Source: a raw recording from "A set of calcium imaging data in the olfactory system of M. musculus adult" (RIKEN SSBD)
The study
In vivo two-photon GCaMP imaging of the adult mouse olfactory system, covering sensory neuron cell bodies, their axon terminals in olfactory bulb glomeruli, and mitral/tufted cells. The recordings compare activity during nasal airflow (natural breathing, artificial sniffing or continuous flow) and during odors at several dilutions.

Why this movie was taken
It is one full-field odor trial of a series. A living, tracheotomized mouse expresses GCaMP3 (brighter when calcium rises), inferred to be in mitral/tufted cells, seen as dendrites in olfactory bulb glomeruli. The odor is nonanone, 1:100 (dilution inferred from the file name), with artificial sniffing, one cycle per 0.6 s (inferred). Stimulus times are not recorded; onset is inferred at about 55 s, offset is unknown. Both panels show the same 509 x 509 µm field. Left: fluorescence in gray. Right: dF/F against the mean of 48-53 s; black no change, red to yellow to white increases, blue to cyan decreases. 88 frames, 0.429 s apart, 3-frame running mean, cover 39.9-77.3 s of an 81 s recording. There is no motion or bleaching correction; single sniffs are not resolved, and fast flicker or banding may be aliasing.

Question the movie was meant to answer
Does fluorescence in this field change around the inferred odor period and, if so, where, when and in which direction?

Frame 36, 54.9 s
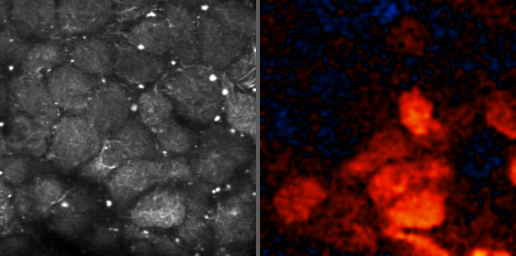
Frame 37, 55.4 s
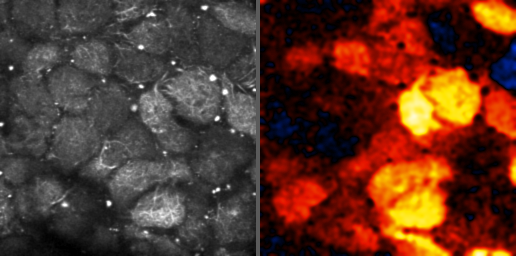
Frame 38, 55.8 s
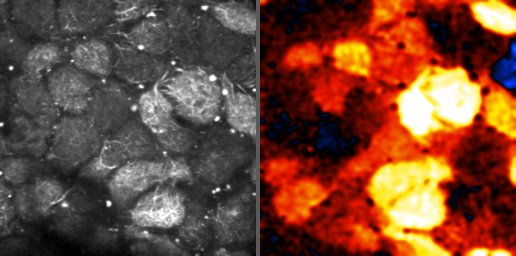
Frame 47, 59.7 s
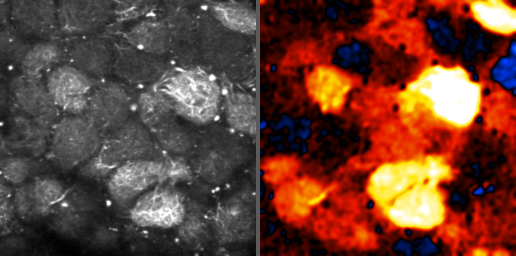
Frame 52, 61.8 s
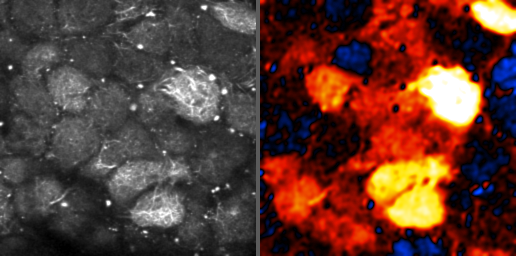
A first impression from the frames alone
An early, fast-fading responder goes quiet during the odor plateau, then reactivates about 5 s after the collapse for over 4 s. Seen: it is among the first to respond. It fades to about reference, and part of it dips slightly below by 66.6-67.8 s while the large neighbour is still bright. It switches back on from about 72.6 s, peaks near +64% at 76.0-76.9 s, and the process at its apex brightens too. From the earlier notes: two repeats show the same late event within about 2 s of the same delay. Known: off-responses occur in some mitral cells. Inference: the delay is long for simple release from fast inhibition. It suggests slow rebound, recurrent excitation within the glomerulus, or a late sensory input such as residual odor or a switch in the air stream. Because it lasts to the end of the clip, its duration is unknown.

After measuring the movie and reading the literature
A smell-driven glomerulus fades, then re-lights late
In one mouse's olfactory bulb, a small input unit (glomerulus) responds strongly when an odor appears to start, nearly switches off while its neighbors stay active, and lights up again about six to eight seconds after they stop, in three of three trials; the cause is untested.

What is seen. In three of three trials, one small glomerulus in one mouse responds in three phases. It rises with the earliest responders, peaks at +2.6 in Nonanone_2 and decays with a time constant near 2.3 s while the large neighbour keeps about 69% of its peak. It does not quite fall silent: just before the collapse it is still about 12% up, and a small true dip follows at 69-71 s. It then rises again, with half-rise 6.1 s after the neighbour's half-fall and a peak of +0.82 against a baseline SD of 0.026; the repeats give 7.7 and 5.7 s, +0.82 and +0.94. The process at its apex re-brightens too but is not quiet in the plateau.

Could processing have made it? Drift is under one pixel, nearby puncta keep their contrast, and the signal is local. A 3-frame mean cannot create a rise lasting over 4 s. The excerpt ends before the event does, so its duration is unknown.

How general is it? Of 17 regions read, 3 reach +0.3 or more late in every trial: this glomerulus, its adjoining lobe (perhaps the same one) and a second glomerulus cut by the lower edge. Two more rise weakly. The edge glomerulus rebounds about 3 s after the collapse and falls again. The staggered delays argue against a single late switch driving both at once, though differing sensitivities to a slow input could also stagger them.

What is untested. No air-only trial, other duration, stimulus record or sensory-axon recording exists here. Response duration is 12.2-12.3 s in every trial, so 'after offset' cannot be told from a fixed time after onset. My slightly favoured cause, recovery of an adapted sensitive channel in residual odor, met contrary evidence: only 3 of 8 strongly fading regions rebound, the most suppressed one does not, and one patch rises late without a clear odor response. The two very strong fading glomeruli both rebound, but that is n = 2 and chosen afterwards. Slow circuit rebound is equally likely.

What is known. The nearest paper opened reports post-odor activation of lateral-bulb sensory glomeruli, with air pressure tested as a cause. OFF juxtaglomerular cells and occasional mitral off-responses are also known. What remains is a reproducible M/T sequence of onset, near-complete fading and delayed re-activation, not found in the passages I could read; the source paper and Lecoq 2009 were unreadable. I rate it a new case of a known kind. Varying odor duration and air-only trials would decide most.

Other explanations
1) Slow circuit rebound without sensory input (release from inhibition, recurrent M/T excitation): about 35%, not separable from the best explanation. For: dip of -0.04 to -0.10 first; late patch without odor response. Against: 4-8 s is long for fast inhibition; the most suppressed ROI (right edge) does not rebound.
2) Late external event (second odor wave, valve or flow switch, mechanosensory): about 20%. For: post-odor OSN responses with pressure tested as a cause (PMC6768483); no stimulus log. Against: staggered half-rises, 70.6-71.2 against 73.9-75.7 s; the small glomerulus is 1.8 s later in Non_1 than Non_2 though the collapse is only 0.2 s later.
3) Locked to onset rather than offset: about 7%. Onset-to-collapse is 12.2-12.3 s in all three trials, so untestable.
4) Spontaneous activity: under 2% (3 of 3 trials, 0.82-0.94 against baseline maximum 0.03-0.06).
5) Focus, motion, bleaching, running mean: under 2%.

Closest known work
NEAREST OPENED: PMC6768483: some lateral-bulb OSN glomeruli respond after odor removal, mainly at low concentration; clean air with vacuum was tested because of pressure. Same: glomerulus-specific post-odor signal. Differs: sensory input, lateral bulb (not seen in the dorsal bulb), just after vacuum onset, no near-complete fading first.
PMC3578271 (opened): juxtaglomerular OFF cells, offset locking proven with three durations; single cells, different cell class, locked to the offset itself.
PMC4219419 (opened): occasional mitral off-responses; adaptive and slow dynamics to long stimuli; no ON-fade-rebound sequence of a glomerulus in the passage read.
PMC6397952 (opened): M/T responses to concentration decrements, single-sniff scale.
PMC8474650 (opened): M/T adaptation; no rebound in passages returned.
PMC7198493 (opened): OSN silencing and recovery, chiefly OMP-knockout; mechanism lead only.
PMC4585128, PMC5719977, PMC7335155, PMC11908152: opened, no matching event in passages returned.
Lecoq 2009, PMC6666444: not open, not read.
LEFT AS NEW: the measured sequence of strong onset, near-complete fading and re-activation seconds later in one M/T glomerulus, 3 of 3 trials. I did not find it in what I could read; these were targeted passages, not whole papers.

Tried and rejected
Focus/motion as cause: rejected, with a small field-wide late loss of puncta contrast noted. Saturated-puncta control: uninformative, replaced by unsaturated puncta. Bleed-through from the large neighbour: rejected for the late event, likely for the apex process in the plateau. 'Fading predicts rebound': rejected as a rule, 3 of 8 fading ROIs. Onset against offset locking: untestable. Blind tile count (38 of 441) is not used as a count of responders because it includes recovery from dips and dim-edge tiles. One guessed paper id was unrelated; searches ran out.

